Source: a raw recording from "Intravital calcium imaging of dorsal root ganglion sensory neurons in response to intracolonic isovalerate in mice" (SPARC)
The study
The authors image L6 dorsal root ganglia in living, isoflurane-anaesthetised NaV1.8-GCaMP6s mice, exposed by laminectomy with the spinal cord stabilised. Isovalerate (200 μM) is given into the colon through a rectal catheter. They ask whether it activates sensory neurons innervating the colon, and whether serotonergic signalling is involved; a separate group gets alosetron, a 5-HT3 receptor antagonist, 10 minutes beforehand.

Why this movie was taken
It is one of many recordings from female and male mice, made to compare neuronal activity at baseline and after isovalerate, with or without alosetron. This animal is in the group without alosetron. Grey is GCaMP6s in NaV1.8 neurons (brighter when calcium rises). Single confocal view, 1.66 µm per pixel, 499 frames over about 1011 s, so about 2 s per frame (the dataset notes say 1 frame per second). Lightly smoothed, gamma 0.7, one contrast for the whole movie; brightness cannot be compared between movies. Movement is not corrected. The enema time and the protocol step covered are not recorded, and colon-innervating cells are not marked.

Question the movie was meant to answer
Does calcium change in any of these sensory neurons during the recording, and if so in which cells, when and in what pattern?

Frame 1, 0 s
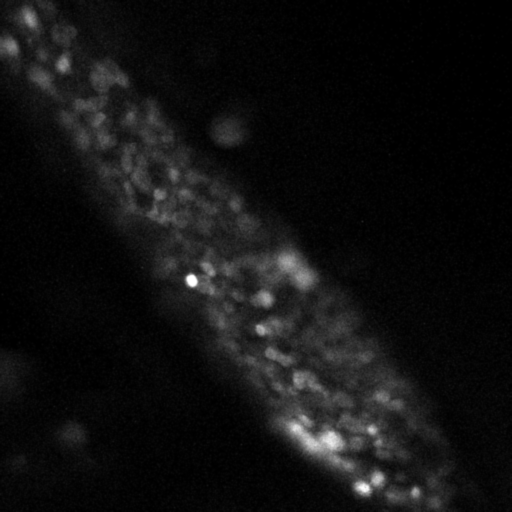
This is a living L6 dorsal root ganglion, an elongated packet of sensory cell bodies whose axons run to peripheral tissues in one direction and to the spinal cord in the other. GCaMP6s reports calcium in the NaV1.8 neurons, mostly nociceptors and other small-diameter afferents. When one fires, spikes reaching the soma open voltage-gated calcium channels, so its cell body should brighten within a second or two and fade over several seconds. Only some L6 neurons innervate the colon, and they are not marked here. In other work, isovalerate stimulates enterochromaffin cells of the gut lining, which release serotonin onto nearby endings through 5-HT3 receptors. The experiment asks whether that signal reaches these somata; without alosetron, the route is open.

Most of the neurons now sit at a low, even calcium signal, many as dim rounded somata. A few stand out: one very bright cell at the ganglion's margin midway along, a cluster along the same margin farther down, and a pair beyond it. These could be spontaneously active, calcium-loaded by injury, or simply rich in sensor; one frame cannot separate these. Dark gaps probably hold NaV1.8-negative neurons, axon bundles or vessels, and hazy somata probably lie outside the focal plane.

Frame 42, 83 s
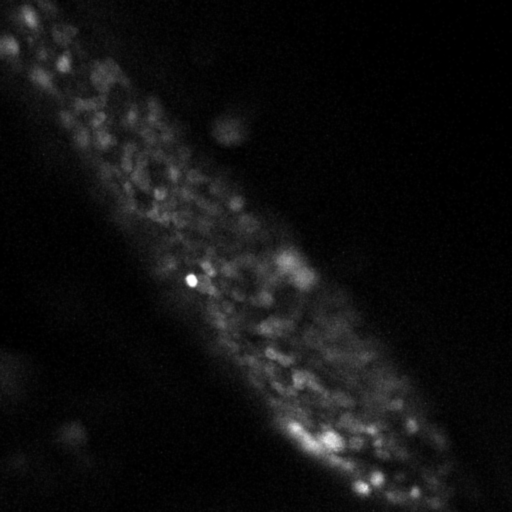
Individual neurons are firing in brief episodes, several of them repeatedly, while most of the ganglion holds steady. The clearest is a mid-ganglion soma already high at 0 s and back near baseline by 14 s; it then rises at 26 and 61 s to nearly the same height, each time losing half its signal in about 6 s. This fits short spike bursts of similar size, each admitting calcium that is then pumped out. A smaller soma just beyond it starts bright and has only weak rises afterwards, so it was probably already mid-transient at the start. The small cell beside the very bright marginal neuron peaks at 30 and again at 63 s, close to the mid-ganglion soma's two bursts, and one near the opposite margin, farther down, does so at 37 and 85 s.

Their neighbours stay put and unchanged, which argues against focus drift. The marginal cluster holds its level; the very bright neuron also never drops, but it saturates the image, so further rises in it would not show. Two loosely matching pairs of bursts are too few to call coordination; this could be ongoing spontaneous activity, and nothing ties it to the colon.

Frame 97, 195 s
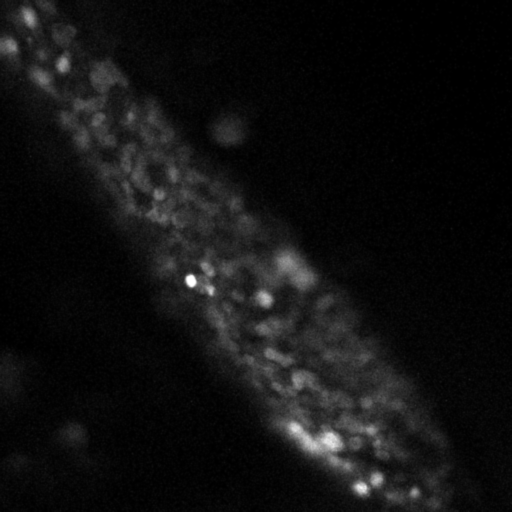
The ganglion keeps up its cell-by-cell firing, and the mid-ganglion soma shows itself to be a near-regular burster. It peaks at 104, 152 and 195 s, each time to nearly the same height and back close to baseline. Intervals of 35–48 s since its 26 s burst are too even for random firing, so either the neuron has a slow intrinsic rhythm or its ending is driven by something periodic, such as phasic contraction of a pelvic organ; the movie cannot say which. The smaller soma beyond it fires at 142 s and more strongly at 185 s. The small neuron beside the very bright marginal cell repeats at 93, 132, 146 and 187 s.

Along the opposite margin, different somata fire in turn, one at 102, 114 and 146 s and another at 118 and 156 s. They lie in hazy tissue, but each rises within a few seconds and decays smoothly over several more while the surrounding tissue stays in place, as calcium transients do.

The marginal cluster stays constant, but one of the pair beyond it dims slowly and recovers by about 200 s while its partner does not, too slow for a spike burst. No population-wide recruitment appears.

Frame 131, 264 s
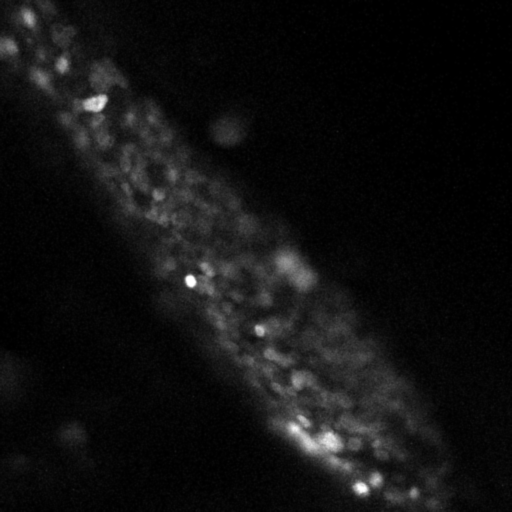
Some neurons now fire together rather than merely in turn. The smaller mid-ganglion soma bursts strongly at 209 and again at 225 s, and a soma about 75 µm away, between it and the very bright marginal neuron, rises in the same two-second frame both times. Matching double bursts in two separate cells suggest a shared drive, for example endings in one contracting or stretched tissue, though coupling within the ganglion is possible. The mid-ganglion burster keeps its own schedule, clearing its calcium by 207 s and firing again at 240 s.

Near the upper end, a previously quiet neuron fires intensely: its calcium begins to climb at 260 s and is among the brightest at 264 s, so it probably spiked for several seconds. Its slightly lobed shape could mean two touching cells active together. Nearby somata hold steady, so focus drift is unlikely. At 264 s the smaller mid-ganglion soma and the elongated neuron beside the marginal cluster also rise.

The small cell beside the very bright neuron repeats at 238 and 252 s. Nothing here separates a colonic response from spontaneous firing, and most neurons stay dim.

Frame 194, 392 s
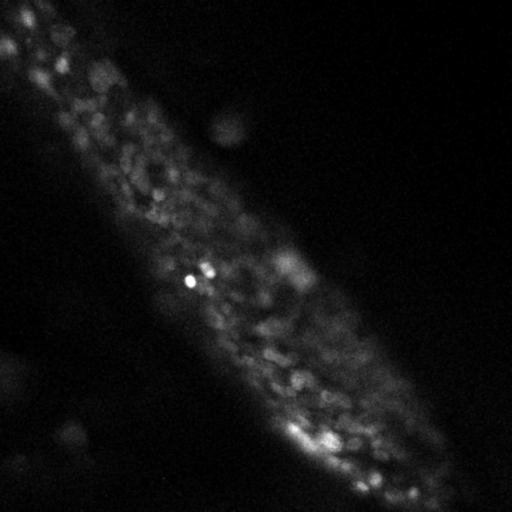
The ganglion stays active, and the two-cell coincidence keeps recurring. The smaller mid-ganglion soma fires strongly at about 272, 298 and 355 s, and the soma between it and the very bright marginal neuron rises with it each time, within a few seconds; around 360 s two hazy somata toward the opposite margin join in. Such repetition across cells up to about 200 µm apart makes a shared drive likelier than chance. The mid-ganglion burster fires separately at 315 and 378 s, its intervals now longer. The upper neuron is back at baseline by about 276 s and stays dim, so it gave one spike burst with calcium cleared in about 12 s.

From 390 s two touching lobes beside the very bright marginal cell brighten together and remain high at 392 s. They lie next to, but are distinct from, the small neuron that has been bursting there since early on. They are probably adjoining somata with shared input or coupling, although one two-lobed cell is possible.

Down the ganglion, one of the marginal pair loses most of its signal over about 350–392 s while its partner fades far more slowly. The tissue is creeping sideways by then, so a small focus shift may explain it. No ganglion-wide recruitment appears.

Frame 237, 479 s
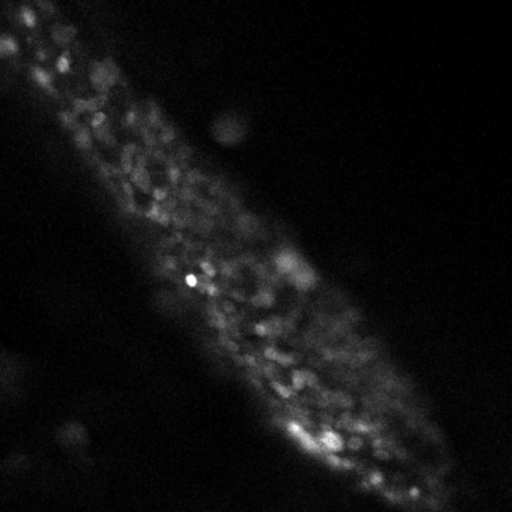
Activity passes among close neighbours and also recurs in the cells that fire together. One of the two touching lobes beside the very bright marginal cell is clearing calcium when it flares again at 404 s, in the same frame that the adjacent repeat burster begins to rise; both are much dimmer by 420 s. The staggered order could reflect shared input or coupling, but that burster fires about every half minute anyway, so chance overlap is equally possible.

At 406–408 s the smaller mid-ganglion soma, the soma between it and the very bright neuron, and two hazy somata toward the opposite margin rise together, strengthening the case for a common drive to a scattered few; a weaker joint rise follows near 420–426 s. The larger mid-ganglion burster, silent since 378 s, fires at full size at 461 s and is decaying by 465 s. One lobe of an elongated pair farther down fires strongly at 469 s, the first time it does so. The cell beside the marginal cluster fires at 420 and 432 s, and another soma up the ganglion from it is rising at 479 s.

One of the marginal pair has been nearly lost since about 420 s, so focus shift may contribute. Nothing here ties the firing to the colon.

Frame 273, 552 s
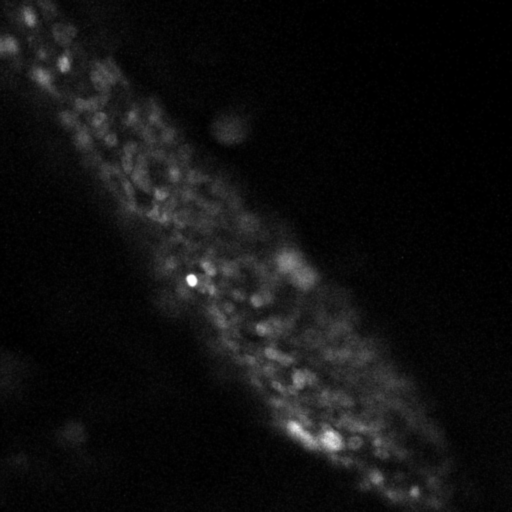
Single somata take turns, with one brief joint event among the cells that have been firing together. At 506 s the smaller mid-ganglion soma and two hazy somata toward the opposite margin rise in the same two-second frame, with a weak rise in their usual partner near the very bright marginal neuron; a soma just inside the marginal cluster brightens too. The neurons involved are the same as before, which favours a recurring shared input over a new response.

Around it, the neuron that was rising up-ganglion of the cluster peaks at 481 s and has cleared its calcium by 491 s, leaving a dim ring around its nucleus, as expected where GCaMP6s is largely excluded from the nucleus. A soma near the lower end, on the opposite margin, fires at 489 and 528 s, each time rising within a few seconds and fading smoothly, so spike bursts are likelier than focus shifts. A cell adjoining the elongated one flashes at 503 s, and the soma inside the cluster fires again at 538 s. Mid-ganglion, a small soma touching the large burster fires at 497, 528 and 554 s, about every half minute, while the burster itself stays silent.

The cluster's lower tail fades gradually while its brightest cells persist; slow calcium decline or focus shift could explain this.

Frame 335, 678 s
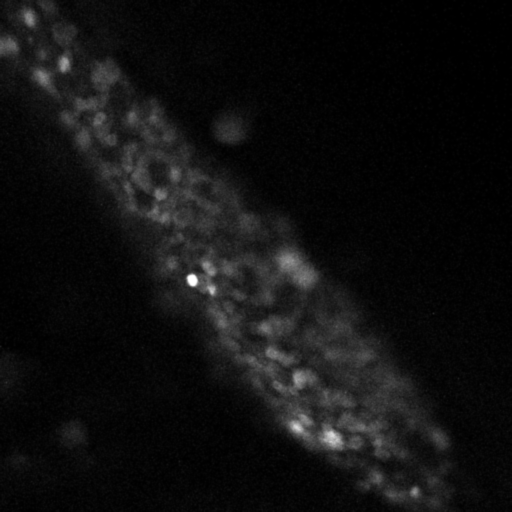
The ganglion continues its scattered firing, and several neurons keep individual rhythms. The small mid-ganglion soma raised at 552 s has cleared its calcium by 572 s and then fires at about 585, 601, 627 and 658 s, still roughly every half minute. The larger burster touching it remains silent, so adjoining somata keep separate schedules. The soma near the lower end, on the opposite margin, fires at 562 s and then stays raised from 599 to about 617 s, much longer than its earlier transients, as if several bursts ran together; it fires again near 637 and 680 s. Its neighbour along the same margin gives a large burst at 577 s. The small neuron beside the very bright marginal cell fires at 587, 642 and 654 s and is bright again at 678 s, when the elongated cell beside the cluster is also near its peak.

The cells that fired together at 506 s show only small shared rises, near 552 and 597 s.

The cluster's lower tail loses most of its signal by about 600 s and then stays low, while one of the pair farther down the same margin keeps fading. Dark, rounded gaps elsewhere become clearer as the tissue creeps sideways, so a slow focus shift now seems likelier than calcium decline.

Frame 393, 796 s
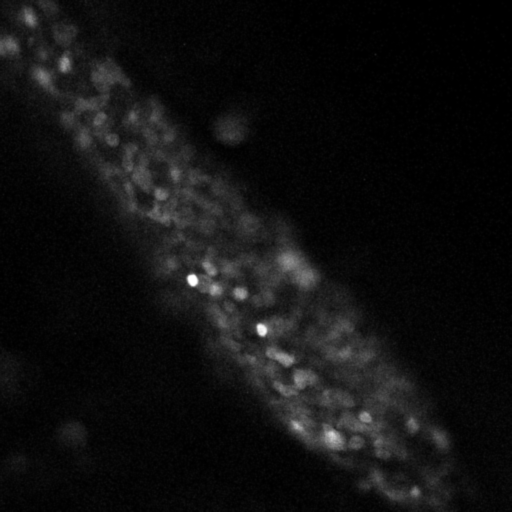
Several neurons come up together at 796 s, the strongest coincidence in the recording so far. The time before it is not silent: the small neuron beside the very bright marginal cell fires at 727, 749, 761 and 782 s, single strong bursts appear in the upper ganglion at 769 s and near the very bright neuron at 782 s, and at 721 s the smaller mid-ganglion soma rises with its usual partner and two hazy somata toward the opposite margin. At 790–792 s two somata on the opposite margin near the lower end rise. Then, within one two-second frame at 796 s, the smaller mid-ganglion soma goes from baseline to rival the very bright neuron, and its partner, a soma adjoining the repeat burster beside the very bright neuron, one lobe of the elongated pair and a soma toward the lower end all rise with it.

These five span more than 300 µm, and several dimmer somata are raised too. Shared sensory drive, including colonic input, could recruit such a scattered set, and the fact that two of them have fired together repeatedly favours a common input. The tissue does not jump or change sharpness here, so movement is an unlikely cause. Most neurons stay dim, so this is recruitment of a few.

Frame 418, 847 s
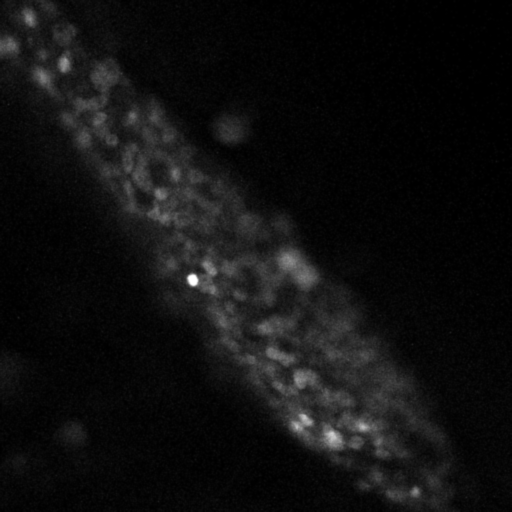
The neurons that rose together at 796 s now clear their calcium at different rates, and some fire a second time together. The brightest mid-ganglion soma stays high until about 808 s and is near baseline by 828 s. Its partner and one lobe of the elongated pair, both falling by 806–808 s, rise again in step at 810–812 s, so a common drive probably came twice. The soma toward the lower end that fired with them is back at baseline by about 806 s. The two on the opposite margin, which had started 4–6 s earlier, decay smoothly like their previous transients, so they too were probably spike bursts rather than focus shifts. One upper-ganglion soma peaks late, at 802 s.

Beside the very bright marginal neuron two cells must be kept apart. The one recruited at 796 s is down by 812 s; the touching repeat burster then fires at 822 and 830 s on its own schedule.

At 847 s the elongated cell beside the marginal cluster fires, together with a soma next to, but distinct from, one recruited at 796 s. The event thus lasted about 30 s, involved few cells and did not grow into sustained or widespread recruitment; a brief colonic input remains possible but unproven.

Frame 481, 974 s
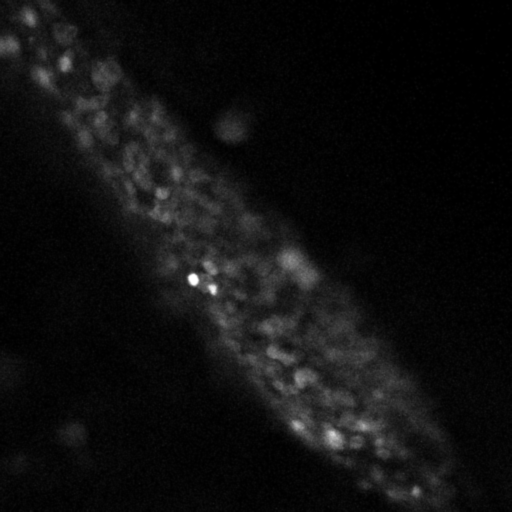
The ganglion returns to scattered firing by individual neurons. The elongated cell beside the marginal cluster, bright at 847 s, has cleared its calcium by 869 s while the adjoining cluster cell stays bright, so this was probably another brief spike burst. The small neuron beside the very bright marginal cell keeps up its repeated bursts, at 851, 861, 903, 912 and 944 s, and is at another peak at 974 s; its recent peaks are broadly similar in size, as from similar bursts. One lobe of the elongated mid-ganglion pair, which took part at 796 s, fires alone and strongly at 905 s. A soma up-ganglion of the marginal cluster gives a large burst at 950 s, and two somata next to each other near the lower end fire together around 922 s and again near 954 s.

The smaller mid-ganglion soma and its partner share one weak rise at 859 s and then stay near baseline, so the cells that fired together have largely fallen quiet. Nothing on the scale of 796 s recurs, and most neurons hold steady. Ongoing cell-specific bursting still fits spontaneous activity best, though repeating units could include colonic or other pelvic afferents.

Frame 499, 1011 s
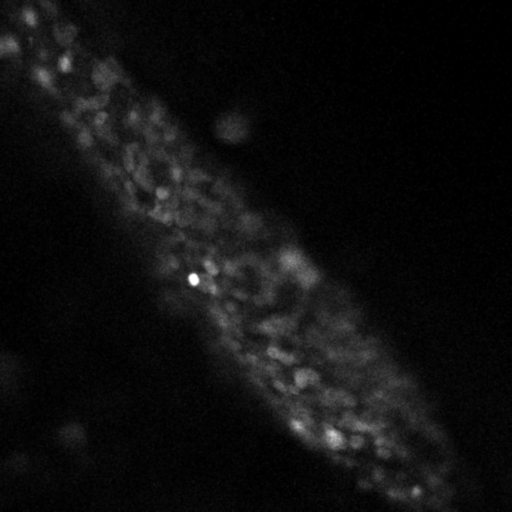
The recording ends with several neurons still bursting in an otherwise steady ganglion. The small soma beside the very bright marginal cell, at its peak at 974 s, has lost most of its calcium signal by 981 s, so spiking probably stopped soon after 974 s and pumps cleared the calcium. It stays low through 1001 s, fires a smaller burst at 1005–1007 s and is falling again by 1011 s. The small mid-ganglion soma fires at 997 s, and two neighbouring somata beyond the marginal cluster fire at 983 and 989 s. Adjacent somata hold steady, so focus drift is an unlikely cause.

Over the whole movie, calcium does change, in some fifty scattered somata, as brief transients. Many repeat, some at near-regular intervals of about half a minute to a minute, and a few neurons fire together repeatedly, most strongly at 796 s. No sustained or ganglion-wide response is seen. Without the enema time or a marker for colonic afferents, spontaneous firing, drive from other pelvic organs and a sparse response to isovalerate cannot be separated.

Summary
In this L6 ganglion, spikes reaching a NaV1.8 neuron's soma should admit calcium through voltage-gated channels, and pumps should then clear it; GCaMP6s reports that cycle. Most somata kept a low, steady signal for 1011 s, while some fifty produced brief transients, probably short spike bursts, about thirty of them five times or more. A mid-ganglion neuron fired nine similar bursts after the start (26 to 461 s), first every 35–48 s and later every 63–83 s, then fell silent. A small soma touching it and one beside the very bright marginal neuron fired about every half minute to the end. An upper neuron fired once, at 260–276 s. The smaller mid-ganglion soma and a partner about 75 µm away rose together repeatedly (209, 225, 298, 408, 552, 721 s), and at 796 s at least five neurons rose within one two-second frame. The very bright marginal neuron never dimmed, but it saturates, so bursts in it would be hidden. The marginal cluster and a nearby pair faded slowly, probably largely through a creeping focus shift.

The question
Calcium does change, in scattered neurons, as transients that rise within a few seconds and fade over several more. Most cells keep their own timing, some nearly regular, but a few share onsets far more often than chance. The 796 s event, preceded by two cells at 790–792 s and followed by a second joint rise at 810–812 s, is the clearest coincidence; the tissue did not jump then, so movement does not explain it. The movie therefore answers which in-focus cells, when and in what pattern. It does not show a sustained or ganglion-wide response, and it cannot show whether isovalerate or colonic input caused any event. Colorectal neurons are under 10% of L6 somata (PMC6513768), so a real response could be this sparse.

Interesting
First, a small set of separate neurons, up to about 200 µm apart, fires together again and again. Common input from one organ or tissue could explain this better than contact between cells; coupling through satellite glia, strengthened in colonic inflammation (PMC4602093), is an alternative. The co-firing is secure, its cause is not. Colonic pressure recording during faster imaging, then a gap-junction blocker, would test it.

Second, some neurons burst at near-regular intervals while the upper neuron fires once. Slow intrinsic rhythm or phasic contraction of a pelvic organ could pace them; in rats, L6 bladder afferents can fire in time with bladder contractions in disease models (PMC5739434). The timing is secure, its meaning is not. Bladder and colon pressure recordings, retrograde tracing and vehicle enemas with logged times would test it.

Third, one of the marginal pair is bright at 264 s but nearly gone by about 420 s, while its partner fades over the whole movie. The tissue creeps sideways by about 5 µm after 350 s, so focus shift is likeliest; loss of a sustained calcium load, perhaps from surgery, is possible. Volumetric imaging with a calcium-insensitive reference would decide.

